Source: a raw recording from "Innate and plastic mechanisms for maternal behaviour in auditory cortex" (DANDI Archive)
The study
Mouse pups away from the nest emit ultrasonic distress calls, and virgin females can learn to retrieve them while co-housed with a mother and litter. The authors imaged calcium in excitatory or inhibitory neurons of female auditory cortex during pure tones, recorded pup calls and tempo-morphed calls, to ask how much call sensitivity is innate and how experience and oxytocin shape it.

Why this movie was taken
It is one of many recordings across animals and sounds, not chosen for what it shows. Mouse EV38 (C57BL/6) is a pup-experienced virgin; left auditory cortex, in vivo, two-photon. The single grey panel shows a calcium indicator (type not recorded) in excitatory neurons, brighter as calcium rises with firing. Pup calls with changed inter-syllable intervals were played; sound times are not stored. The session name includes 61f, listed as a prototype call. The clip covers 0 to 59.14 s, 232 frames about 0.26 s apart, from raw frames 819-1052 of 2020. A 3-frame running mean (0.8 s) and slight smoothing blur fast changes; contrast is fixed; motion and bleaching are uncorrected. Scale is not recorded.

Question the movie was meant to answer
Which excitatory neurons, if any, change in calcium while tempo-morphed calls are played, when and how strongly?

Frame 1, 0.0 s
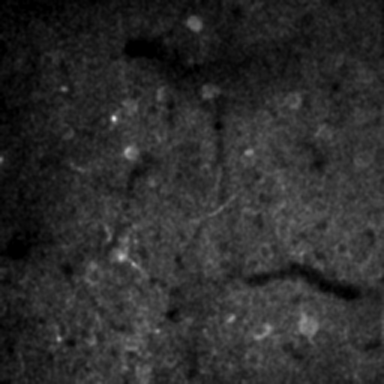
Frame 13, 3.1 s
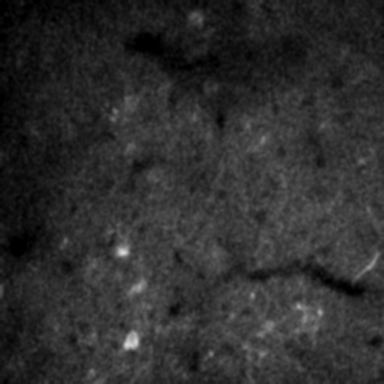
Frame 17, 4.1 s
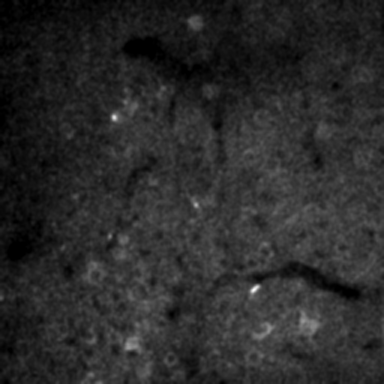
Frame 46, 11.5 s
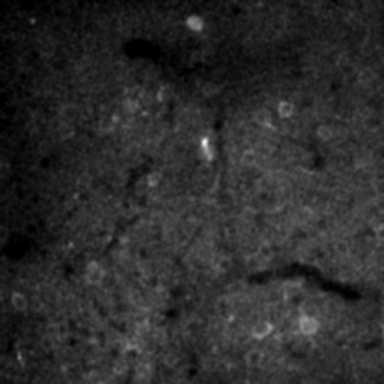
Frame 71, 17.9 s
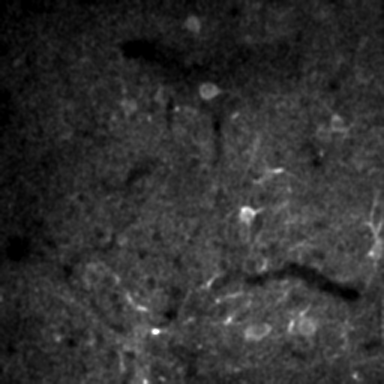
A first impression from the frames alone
A specific pairing of one soma and a distant oblique process recurs three times. The left-hand soma with its short process and the thin oblique process at mid-field are bright together at 0.0, 8.4 and 32.0 s. The process lies on the same line each time and is missing from most other sampled frames. The curved lower-left process is bright at 8.4 and 32.0 s and only faint near 1.5 s. The notes treat these as separate flares. A recurring combination could be one neuron seen in pieces, with an axon or dendrite crossing the plane, or a fixed subgroup sharing input. It would refine the summary's 'changing membership': part of the membership may be stable. Brain movement near 9 s affects only the second occurrence, and that rise began before the shift.

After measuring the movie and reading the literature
Distant process and cell body flash together repeatedly
A thin fibre lit up seven times in two recordings of one mouse's brain, each time with the same distant cell body, most likely because both belong to one neuron, although no joining piece was seen.

The test that would settle this, following the fibre through a depth stack, cannot be run, and in-plane path tests did not establish a link. What follows concerns one soma and one process in one mouse.

What is seen. The oblique process brightened seven times in two one-minute excerpts of the same field, three during calls and four during tones. The left-hand soma and its short process were active in 7 of 7. The tone recording is a genuine replication: masks drawn on the call clip were transferred unchanged. Maps seeded from the soma or short process, required to hold in both recordings, leave only the soma, its upper process and this line at the 0.45 threshold.

What fails. The curved lower-left process is not a stable third member: 2 of 6 of its call-clip peaks and 0 of 3 tone peaks match the line. Its shared call-clip events do leave a residual correlation of 0.37. The dendrite touching the line at 32 s matches in 0 of 10 peaks.

What weakens the single-cell reading. Only 7 of 11 soma peaks reach the line above threshold. Line amplitude follows the short process closely in tones (r=0.99, five events) but the soma loosely (r=0.42, eight events). The tone soma-line correlation only just clears its null, and with non-overlapping frames one of three phases does not. The pairing is also not unique: 26 of 2,666 distant active pairs are as consistent. Those may be other neurons seen in pieces, or cells that fire together; this was not determined.

Could processing create it? Running means widen events but cannot pair distant structures: the short-process correlation stays at 0.61-0.77 with every third frame. Motion does not make the line appear, though it distorts soma size. A single plane hides any joining piece. The excerpt limits the count to seven events of about a minute each, and the whole recordings remain untested.

Interpretation. One neuron cut by the plane is about 85% likely. Missing line events fit weak spread into a thin neurite, or depth shift (inference). Dendrite or axon is undetermined. Shared input between two cells remains possible at about 12%. Call coding is untested, since sound times are absent.

Literature. Disconnected pieces of one neuron in a field are a recognised problem, soma-dendrite coupling is established, and correlation alone is a known weak link for distal dendrites. The source paper could not be read. Nothing here shows a stable subgroup of neurons; it cautions against counting every flashing structure as a cell.

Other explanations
Separate cells with shared input (about 12%). For: about 1% of distant active pairs are as consistent; soma-oblique amplitudes are only loosely related; population flares occur. Against: 7 of 7 oblique events match across two stimulus sets, and the proximal short process scales with the line. Not excluded.

Motion or depth artefact (about 1-2%). For: event 2 overlaps a shift, and soma size at 3.3 and 9.2 s is affected. Against: events 1 and 3 had small shifts, and the line is below threshold at seven motion peaks. Depth changes may explain the 3.3 s miss (inference).

Chance or smoothing (<1%). Against: circular shifts, non-overlapping frames and random masks.

Line belongs to the right-hand dendrite (about 1%). For: they touch in projection at 32 s. Against: 0 of 10 of its peaks match.

Curved process is part of the same neuron. For: 2 of 3 call-clip oblique events include it, with partial r 0.37. Against: it fires alone in both recordings, and 0 of 4 tone oblique events include it. Branch-specific activity is not excluded.

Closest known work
Nearest, opened in part: PMC12121936. Same: one structure can appear as disconnected regions far apart in a field, and regions of one neuron are grouped by correlated activity. Differs: validated on hippocampal CA3 axons; its r>0.8 screen is higher than the values here.

PMC6974354 (opened in part). Same: soma, trunk and tuft strongly coupled in vivo; branches of one neuron at mean r 0.92, under 3% branch-specific events. Differs: reconstructed layer 5 cells in visual cortex; higher correlations than here.

PMC10153397 (opened in part). Same: merges soma and dendrite regions in dense labelling, and warns that correlation alone is a poor link for distal dendrites. Differs: hippocampal CA3.

PMC8387235 (opened in part): related maternal-behaviour work; passages found concern photometry.

PMC6664352 (not opened, abstract): review of soma, axon and dendrite signals.

Left as new: only this one example in this dataset; no new principle.

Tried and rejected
- Bridge tracing from soma to line: not established. Cost p was 0.20 and 0.06 and 0.065 from the upper process; 0.04 from the short process, whose mean-intensity p of 0 is biased because the path starts on a bright neurite.
- Curved process as third stable member: rejected.
- Right-hand dendrite as parent: rejected.
- Uniqueness of the pairing in the field: rejected, 26 of 2,666 distant pairs are as consistent.
- rec_15980573 matched at nine zooms: no match, best 0.20.
- Oblique rise leads the soma by about one frame: within the running mean, so no claim.
- Could not be run: depth stack, all 2,020 raw frames, unsmoothed traces, sound times.

